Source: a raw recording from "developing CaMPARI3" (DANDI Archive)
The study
CaMPARI is a fluorescent calcium sensor that violet light converts permanently from green to red while calcium is high. It also dims reversibly on binding calcium, opposite in sign to GCaMP. The authors expressed CaMPARI1 and candidate variants in mice with viral vectors and compared them by two-photon imaging of visual cortex.

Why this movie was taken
It is one of many recordings made for that comparison. Living mouse C5 (P60), CaMPARI1 by local AAV injection, primary visual cortex, 150 µm deep by the recording's name, 950 nm excitation. Whether stimuli were shown, and whether photoconversion came before, are not stated. Left: fluorescence (higher calcium is darker). Right: same area, fall below each pixel's 85th percentile in the clip, in noise units, from 1 (black) to 13 (white); higher calcium should be brighter. 150 frames, 0 to 29.8 s, 0.2 s apart, each averaging 6 raw frames (30 Hz), smoothed over 0.30 s; only the central 320x492 px of 512x512. Scale not recorded; the view may be rotated or mirrored. The excerpt was placed around the clearest local dip in the authors' traces, so it is not random. Flickering mottle is noise; movement, bleaching, stray light and vessel shadows are uncorrected and can also show.

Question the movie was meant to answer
Does CaMPARI1 fluorescence change over time in this field, and if so where, when, and is it local or field-wide?

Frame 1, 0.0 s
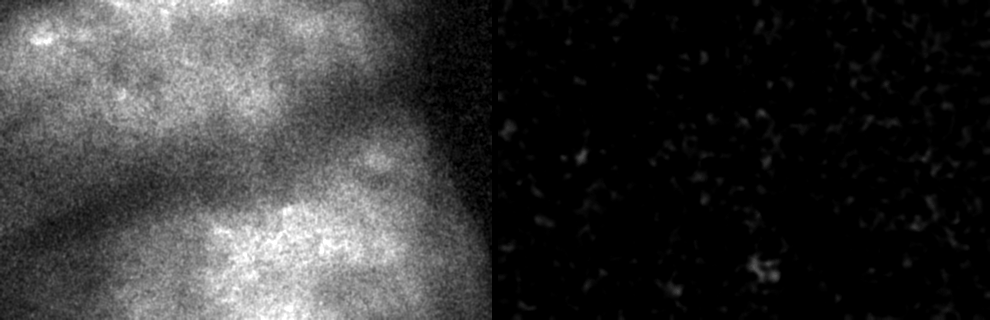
This is layer 2/3 of the visual cortex in a living mouse, judging by the stated depth. Virally delivered CaMPARI1 fills neurons and the neuropil between them, the mesh of dendrites and axons. When a neuron fires, voltage-gated channels admit calcium, which binds the sensor's calmodulin domain and dims its unconverted form. Pumps and exchangers then clear the calcium, and fluorescence recovers over about a second or more. Active neurons should therefore darken and then brighten again, without the permanent conversion that needs violet light. The recording asks whether such dips occur, and whether they belong to single cells or the whole tissue.

Labelled tissue lies on both sides of a dark oblique band, probably the shadow of a surface vessel whose blood absorbs light. A few compact bright spots could be somata or strongly expressing processes, but diffuse neuropil signal hides most cell outlines. The dark far flank may lack expression or be shaded.

At this moment the field looks near its low-calcium baseline: the dip map is mostly empty, with no field-wide fall. The clearest patch, within the brightly labelled tissue below the band, is small and weak. One frame cannot separate a calcium rise there from noise or slight movement.

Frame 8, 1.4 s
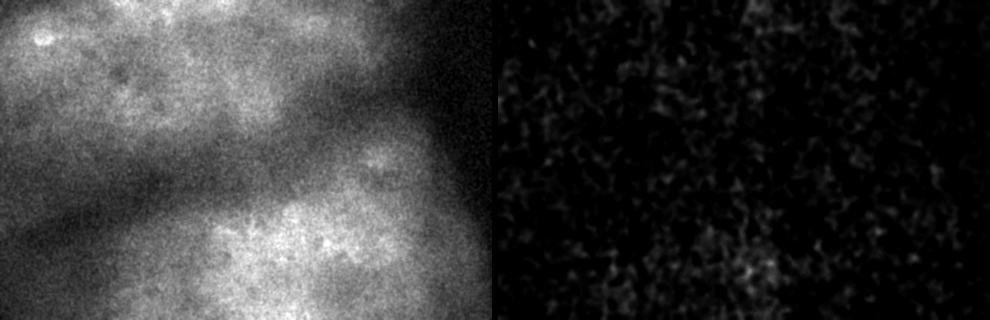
The labelled tissue begins to dim together, as expected if calcium is rising across the neuropil, though the fall is only about 5% by 1.4 s. The dip map stays nearly empty until about 0.8 s, then fills over roughly 0.6 s with faint signal on both sides of the vessel band. The deepest fall lies around the patch noted earlier, which faded slightly and then broadened into its surroundings. The sparsely labelled flank changes less.

This spread suggests many dendrites and axons becoming active at nearly the same time, more than one neuron firing alone. Cortical networks are known to produce such synchronous activity spontaneously or after visual input; which applies here cannot be told. No soma clearly stands out.

The tissue also slides sideways by about one pixel over the same interval. A shift that small cannot dim the whole field, since bright and dark parts would trade places, but it shows that the brain is moving, so a change of depth or of blood absorption could also be acting. Part of the deepest patch falls in a faint straight column that continues across the band, which no group of neurites would form.

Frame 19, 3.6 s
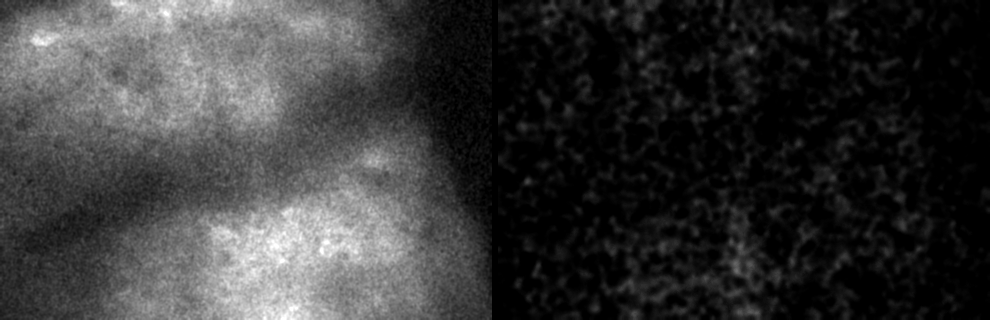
The neuropil stays weakly dimmed instead of returning cleanly to baseline, so no single brief calcium transient explains this interval. Mean fluorescence eases by less than 1% around 2.8 to 3.0 s and is lower again by 3.6 s. Continuing activity in overlapping dendrites and axons would fit, with slow calcium unbinding perhaps prolonging the dip.

The main patch extends toward the vessel band by about 2.2 s, remains visible through 2.8 s, then weakens. Part of it belongs to a faint straight dim column that crosses tissue and shadow alike and creeps steadily across the field, which points to the scanning and not to neurites. The patch is therefore weaker evidence for a local group of active processes than its shape suggests.

A smaller focus near the band is the better candidate. It strengthens around 2.2 to 2.4 s, when it falls by roughly 13% relative to its surroundings, and is largely lost by 3.2 s. One process or a small cell admitting and then clearing calcium would fit that speed. The tissue is still sliding back from its earlier sideways shift, however, and no cell outline confirms the site.

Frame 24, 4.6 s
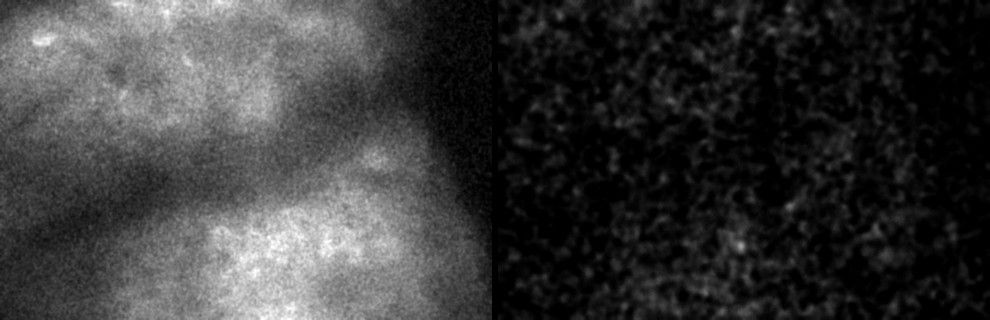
Calcium may now be rising at one point inside the main patch. A compact focus emerges there around 4.0 s, strengthens by 4.2 s and holds through 4.6 s, longer than the 0.3 s smoothing alone would explain, while the diffuse dip just below it fades. If this is calcium, one dendrite, bouton cluster or small soma is probably still admitting it while its neighbours clear theirs. Its fall of about 9% beyond the surroundings is smaller than that of the earlier focus near the band, and similar fluctuations occur elsewhere in this tissue, so it could be chance. Without a scale or a visible cell outline, I cannot choose between them.

A second, slightly elongated focus appears at about 4.2 to 4.4 s and persists to 4.6 s, at the margin of the brightest neuropil and well away from the earlier one. It lies on a small bright structure, which loses contrast there. A short stretch of neurite admitting calcium would fit, as would that structure slipping slightly out of plane.

The wider neuropil dims by a further 1% or so and does not recover, so these foci sit on a continuing weak field-wide fall.

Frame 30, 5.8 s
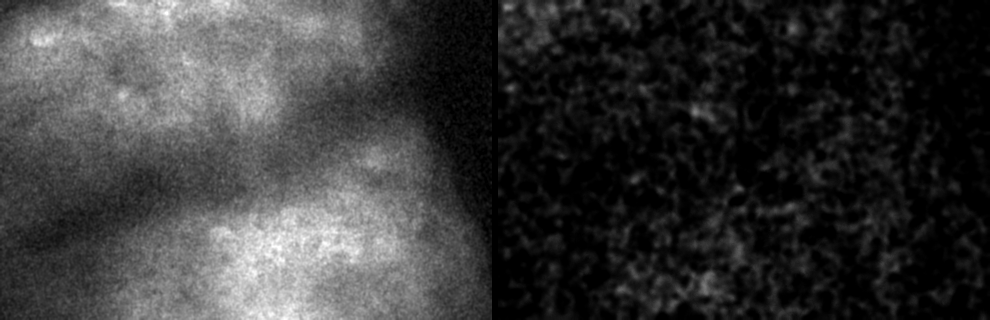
Calcium, if that is the cause, falls at one site while other small sites become active, so the activity looks patchy rather than like one spreading wave. The compact focus inside the main patch fades into its surroundings by 5.0 s, roughly a second after it appeared. That is plausible for calcium clearance and sensor recovery in one neurite or small cell, although the wider neuropil stays dimmed by a constant 5%.

Across the vessel band, a new focus strengthens from about 5.0 s, lengthens by 5.6 s and persists at 5.8 s. Its fall of roughly 13% relative to its surroundings stands well outside the ordinary mottle, so a dendrite still admitting calcium would fit, but no cell outline confirms it.

The focus at the margin of the brightest neuropil deepens to about 5.2 s, then stretches along the tissue's edge, where a small shift alone could create a line. The far bright spot also loses brightness as dips gather around it. Tissue position is steady to within a fraction of a pixel over this second, so sideways movement is a weak explanation for the new sites. A small local change in depth is not excluded.

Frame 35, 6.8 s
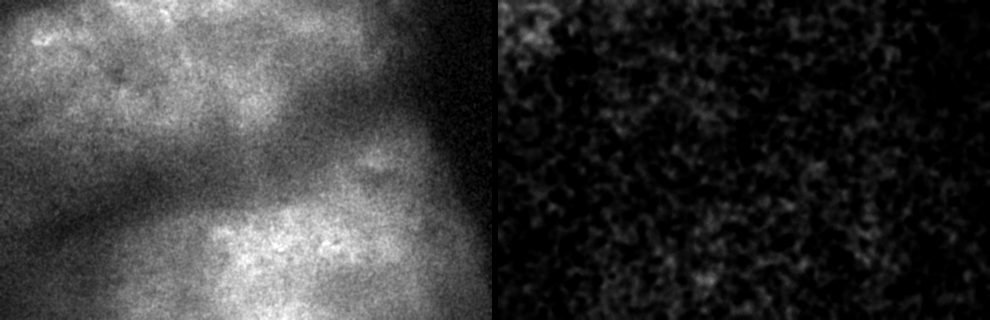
The structure at the far bright spot now dims more than the tissue around it, while the rest of the neuropil holds a steady, weak dimming. The dip there builds gradually and is the strongest local signal by 6.8 s, when the spot has lost about 13% of its fluorescence and the field only about 5%. Dendrites or a cell at that site could be admitting calcium independently of the main patch. The spot changes outline slightly beneath the dip, which a small local shift in depth would also produce.

The focus across the vessel band is weakening but still present at 6.4 s, and is mostly gone by 6.8 s, over a second after its strongest point. Extrusion by pumps and exchangers followed by sensor unbinding would fit that pace. The main patch shrinks to a small, weak remnant.

These local recoveries are not part of a general clearance, because mean fluorescence changes by less than 1% over this second. Fine structure in the brightest neuropil keeps its contrast and position to within the noise, so there is no sign that the whole imaging plane moved. Local displacement at the spot remains possible, and I would not yet call its signal neuronal activity.

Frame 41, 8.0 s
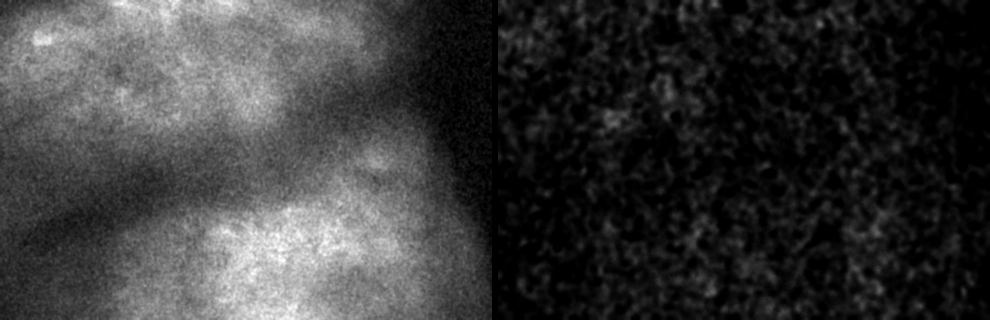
Calcium, if it drives these dips, eases briefly across the field and then rises weakly again. The neuropil is least dimmed around 7.2 to 7.4 s, close to the level of the earlier pause near 3 s, when the main patch's remnant has nearly gone; faint dips then refill both sides of the vessel band by 8.0 s. Renewed network activity after partial clearance would fit, but the change is only 1 to 1.5%, and a change in blood absorption or illumination would look the same.

The far spot is dimmest around 7.0 s and recovers after about 7.4 s, regaining a compact outline. Calcium leaving a cell over one to two seconds could do this. The change of outline keeps a small local movement possible, although the tissue as a whole shifts by only a fraction of a pixel.

A new focus builds from about 7.4 s to 8.0 s in the tissue across the band, with a fainter one beside it. Its gradual growth in one place could be calcium in a dendrite or small cell. No cell outline marks either site.

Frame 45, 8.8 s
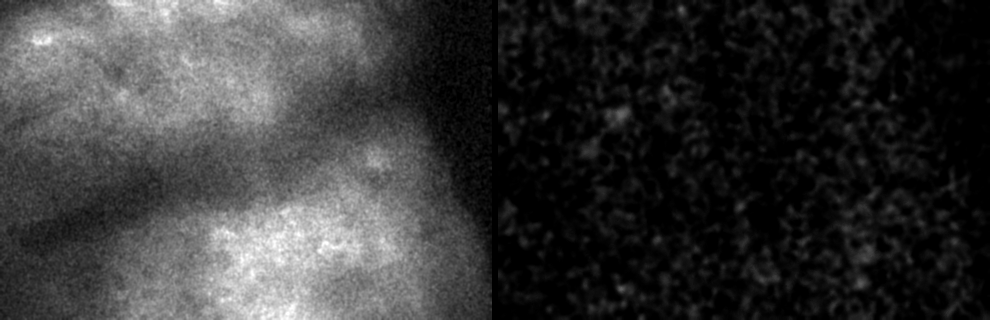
The weak dimming that returned by 8.0 s reaches its deepest point around 8.4 s, about 5.5% below baseline, and then lifts, so that by 8.8 s the dip map has emptied around the vessel band and over part of the brightest neuropil. Calcium clearing from dendrites and axons could do this. So could a change in blood absorption or illumination, since the lift is shared. Fine structure in the brightest neuropil keeps the same contrast and position throughout, which gives no support to a general change of focus.

The focus across the band behaves differently: it stays through 8.8 s while most of its surroundings recover, and its fainter companion weakens. Having lasted about 1.4 s, and now about 9% below its own surroundings, it is more than frame-to-frame noise, and continuing calcium entry into a dendrite or small cell would fit. Its slight displacement and lack of a cell outline leave local tissue movement possible.

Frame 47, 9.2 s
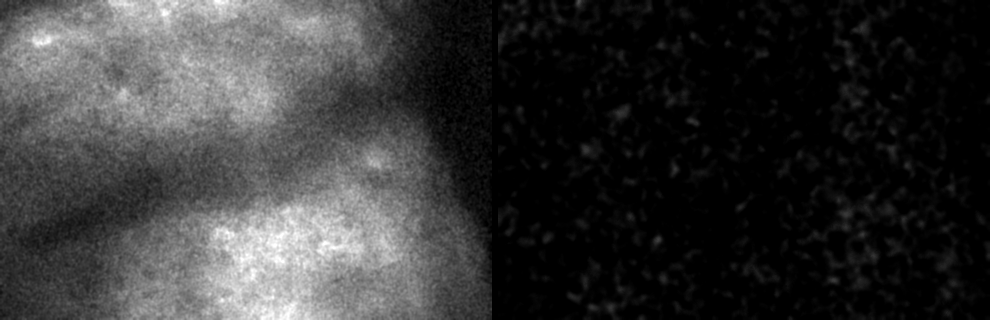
The neuropil returns close to its low-calcium baseline, the most complete recovery since the first dimming. If calcium caused the dips, extrusion and sensor unbinding have now largely caught up with entry. The dip map empties steadily from 8.8 to 9.2 s on both sides of the vessel band and within the shadow itself. Only faint residues remain, mainly toward the sparsely labelled flank.

The focus across the band is still distinct at 9.0 s but weak by 9.2 s, fading in place alongside its fainter companion. Most of that fade follows the shared brightening of the field, because the site is still dimmer than its own surroundings. It has outlasted the dimming around it, which would fit slower clearance in a dendrite or small cell after about 1.6 s of raised calcium.

The bright spots and fine structure hold their shape, so this step shows no obvious shift. A change in blood absorption or illumination, or a shift too small to see, still remains possible, because a recovery that includes the shadow need not be neuronal.

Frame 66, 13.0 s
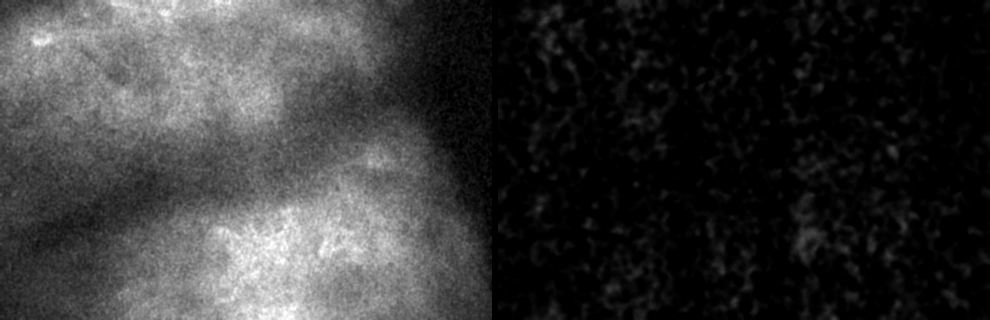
Fluorescence rises across the whole field to its highest level so far, then drops quickly. Mean brightness climbs past the baseline to a peak at about 11.2 s, some 12% above its low point near 8.4 s, and falls by about 8% between 11.2 and 13.0 s. The dip map is empty from about 10.4 to 11.8 s because the tissue is then above its baseline. Calcium being cleared and then entering again could move CaMPARI1 this way, but the vessel shadow rises by the same fraction as the labelled tissue, and such a uniform change fits altered blood absorption, illumination or depth better than neurons that differ in their firing.

Weak dips return by 12.4 s on both sides of the vessel band. A small irregular patch appears at the edge of the brightest neuropil by 13.0 s, but it lies in a faint straight dim column crossing the field and falls little further than chance allows, so it is poor evidence for active dendrites. A fainter dip starts at the far bright spot at the same time.

Across the band, a thin dark line that was faint before, probably a capillary, becomes clearer from about 11.2 s, and the tissue moves by somewhat under one pixel. Some movement therefore accompanies these changes.

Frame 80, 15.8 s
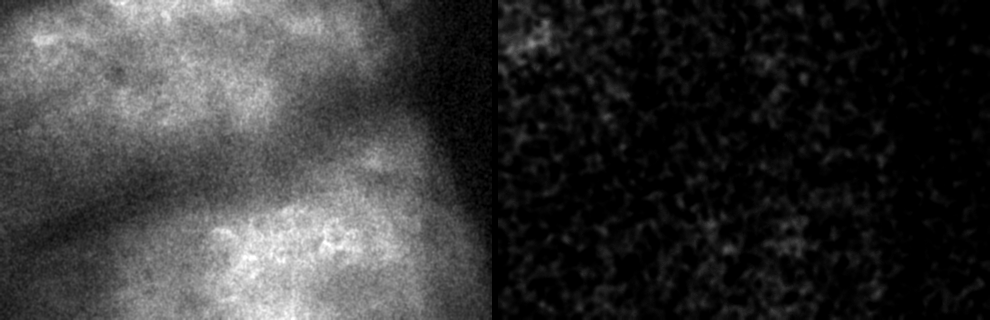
The neuropil brightens slightly, then dims weakly again, while the structure at the far bright spot departs from it. The irregular patch at the edge of the brightest neuropil breaks up between 13.4 and 14.0 s, and shared dimming is least at about 14.4 to 14.8 s, before fluorescence falls by some 2% to 15.8 s and faint dips return across the field.

Around the far spot, a weak dip is already present at 13.2 s, stays nearly level to about 15.0 s, and then deepens to become the strongest local signal by 15.8 s. The spot has then lost about 13% against 3% for the field. A soma or thick dendrite beginning to fire, with nearby processes, could dim in this graded way.

The thin dark line across the band, probably a capillary, fades from its clear state by about 15 s to the faintness it had earlier. A calcium rise cannot fade a capillary, so a small change of depth near this side of the band is likely. Contrast in the brightest neuropil holds steady, however, so the movement may be slight or local, and it does not by itself explain why the spot dims so much more than its neighbours.

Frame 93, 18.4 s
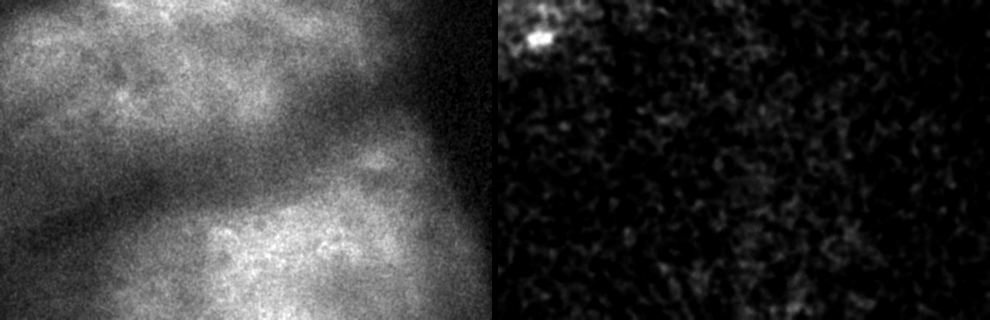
The structure at the far bright spot undergoes the strongest local dimming so far, either because its calcium is rising or because it is leaving the imaging plane. The diffuse dip there narrows to a compact focus by 16.6 s, then deepens steadily to 18.4 s, when the spot has lost about a quarter of its fluorescence while the field has lost only 4%. The dip matches the spot's own outline.

A soma or thick dendrite firing repeatedly could build up calcium over two to three seconds, whereas a single spike would normally give a faster onset. The tissue also slides sideways by up to about one pixel meanwhile. Such a slide alone would dim the spot by no more than 2%, so sideways movement cannot be the cause, but it may come with a change in depth.

Other structures bear little sign of that: fine detail in the brightest neuropil keeps about 95% of its usual contrast, while the spot's falls by well over a third. Drift of the whole plane is therefore a weaker explanation than a change at this site, either calcium or a local tilt of the tissue. The spot's recovery will be a further test.

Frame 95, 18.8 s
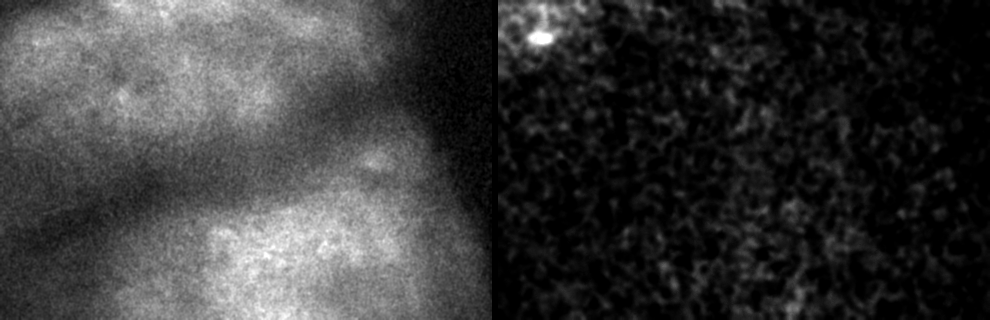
The structure at the far bright spot goes on dimming slowly while the neuropil begins to follow it weakly, so calcium there, if that is the cause, has not started to clear. Its compact focus keeps its place and widens through 18.8 s, and the surrounding dip grows, including a faint streak leading away from it. The map is already at its display limit in the core, but the fluorescence shows that the spot has now lost about 27%. A soma or thick dendrite still firing, with calcium also rising in nearby processes, would fit, but neither the streak nor the focus has a matching cell outline in the fluorescence.

Faint dips also multiply on both sides of the vessel band and within its shadow, changing the sparsely labelled flank least. They remain far weaker than the focus. Shared network input could dim the neuropil, but the shadow's involvement keeps blood absorption, illumination or focal drift in play. Bright structures barely change shape over these 0.4 s, so no fresh shift is evident, though the tissue remains displaced by up to about a pixel. The spot's recovery is still the missing test.

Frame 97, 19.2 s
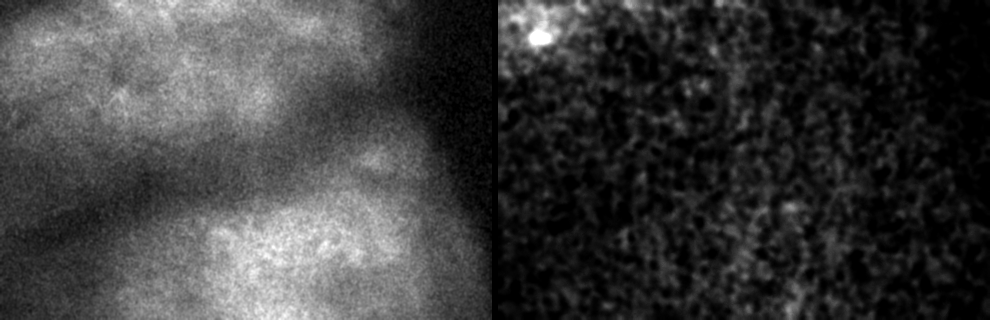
The whole field now dims sharply, while the structure at the far bright spot reaches its lowest level. Mean fluorescence falls by more than 2% between 18.8 and 19.2 s, to about 8% below baseline, the deepest field-wide dimming so far, on both sides of the vessel band and through its shadow. The spot loses only another 1.5%, so most of the change here is shared. If calcium is the cause, entry at the spot has nearly stopped outpacing clearance, and many dendrites and axons are joining in.

The focus keeps its place but becomes rounder by 19.2 s as the dip around it brightens and fills in. The streak noted at 18.8 s merges into this broader dip, which weakens the idea that it was a single neurite.

A small focus also strengthens at the margin of the brightest neuropil, on the same bright structure that dimmed between about 4 and 6 s. One neurite active more than once would fit, but an edge is also sensitive to movement, and the tissue is still displaced by about a pixel.

Shared network activity could contribute to the field-wide fall, yet tissue and shadow dimming together also fits focal drift, blood absorption or illumination.

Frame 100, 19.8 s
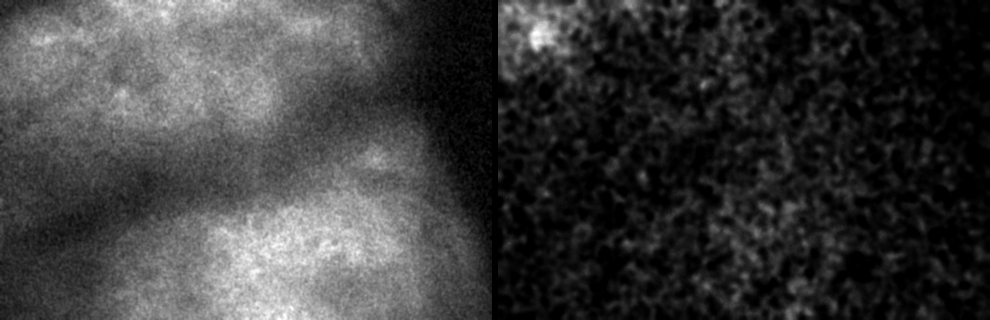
The field and the structure at the far bright spot turn together toward recovery, either because calcium is now cleared faster than it enters or because the tissue is moving back. The spot is dimmest at about 19.2 s, some 28% below baseline, and the field at about 19.4 s. Its dip loses its very strong core between 19.4 and 19.6 s, and by 19.8 s is weaker and more ragged, while the spot itself becomes visible again in the fluorescence. A soma or thick dendrite ending a run of spikes could brighten as calcium is pumped out and leaves the sensor, though the surrounding dip persists and recovery is only partial.

The awaited test does not favour calcium alone. The tissue starts to slide back from its displacement of about a pixel as the spot brightens, and the spot near the band becomes rounder and brighter too. Movement therefore probably contributes, although fine structure in the brightest neuropil has changed little.

Elsewhere the neuropil recovers unevenly. Dips thin out along much of the vessel band, and the small focus at the margin of the brightest neuropil fades, but diffuse dimming remains within that neuropil.

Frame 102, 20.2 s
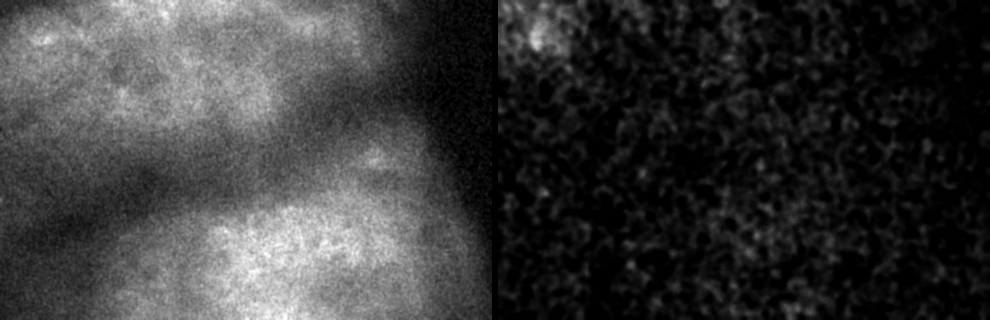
The structure at the far bright spot keeps recovering, as it would if calcium were being cleared, and the surrounding neuropil brightens with it. Its dip shrinks steadily from 19.8 to 20.2 s while the spot becomes brighter and more compact. The recovery is lopsided, though: one side of the focus clears first, leaving a narrow remnant along the opposite flank of the spot. Uneven calcium clearance in a soma or thick dendrite could do this, but a spot returning to the imaging plane slightly displaced would leave the same one-sided residue, so movement remains a strong rival.

The diffuse dimming also lifts within the brightest neuropil, around the vessel band and in its shadow, without an obvious change in the larger structures. Dendrites and axons clearing calcium could contribute, but a recovery shared with the shadow again favours at least some focal drift or change in blood absorption. Weak dimming still surrounds the far spot, so neither component has fully ended.

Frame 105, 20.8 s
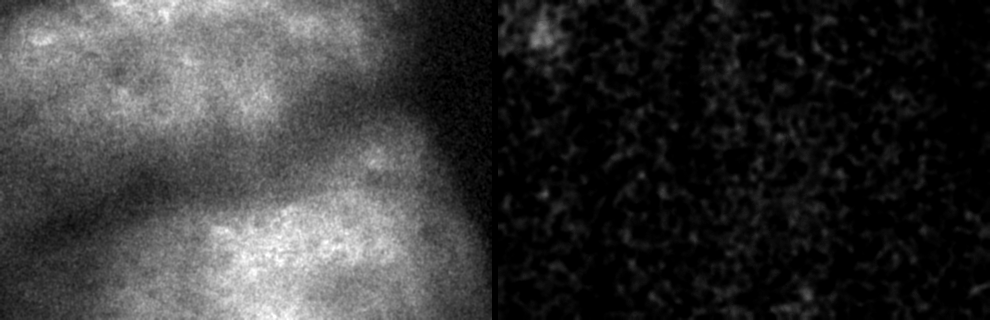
The structure at the far bright spot goes on recovering, and if its dip reflects calcium, clearance still outpaces entry about 1.4 s after recovery began. The dip weakens in place through 20.8 s, and its one-sided remnant fades into a fainter, more even patch; the spot has regained nearly half of its loss. A soma or thick dendrite extruding its last calcium, followed by slow unbinding from CaMPARI1, would fit. However, the tissue is also completing its slide back by a fraction of a pixel, so the changing shape of the remnant says little about where calcium clears first.

The wider neuropil also approaches baseline, with dips thinning on both sides of the band and across its shadow; shared clearance, blood absorption, illumination or drift could explain that.

A small focus low in the brightest neuropil becomes clearer by 20.8 s as its surroundings brighten. It is not new, since the same place was already dim during the field-wide fall around 19 s, and it has lasted longer than its neighbours. One neurite that stays active is possible, but the dip is only about 5% deeper than its surroundings, and no cell outline supports it.

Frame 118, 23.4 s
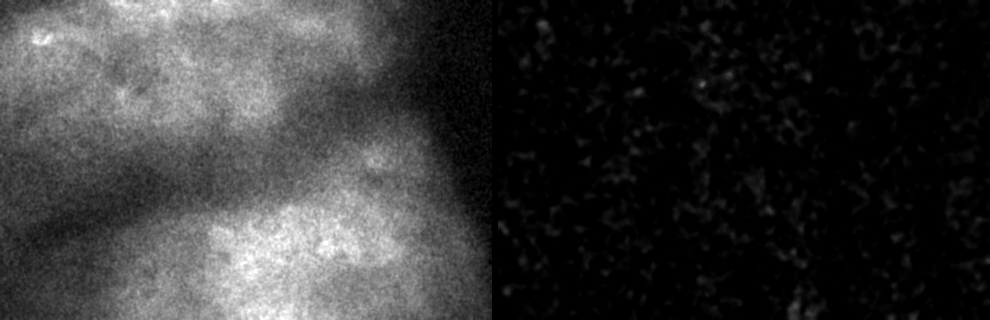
The structure at the far bright spot returns close to its low-calcium baseline, so if calcium caused its long dip, clearance is now nearly complete. The dip shrinks to a remnant by 21.6 s and is hardly above the background from 22.0 s, about 2.6 s after recovery began. The spot is then still about 5% short of its baseline and closes that gap slowly. Extrusion from a soma or thick dendrite, followed by slow sensor unbinding, would fit such a tail. The spot also becomes sharper, with a hooked outline, as it brightens. A cell regaining fluorescence would show its outline again, and so would one returning to the imaging plane; fine detail in the brightest neuropil stays as it was, which argues against a large change of plane across the field.

The wider neuropil is quiet apart from weak fluctuations. Across the band, a faint cluster of dips appears around 23.0 s, where a small bright spot is fading, which suggests a slight local shift.

The small focus low in the brightest neuropil stays in about the same place through 23.4 s, though it weakens between. Continuing activity in one neurite is possible, but so shallow a dip leaves it unproven.

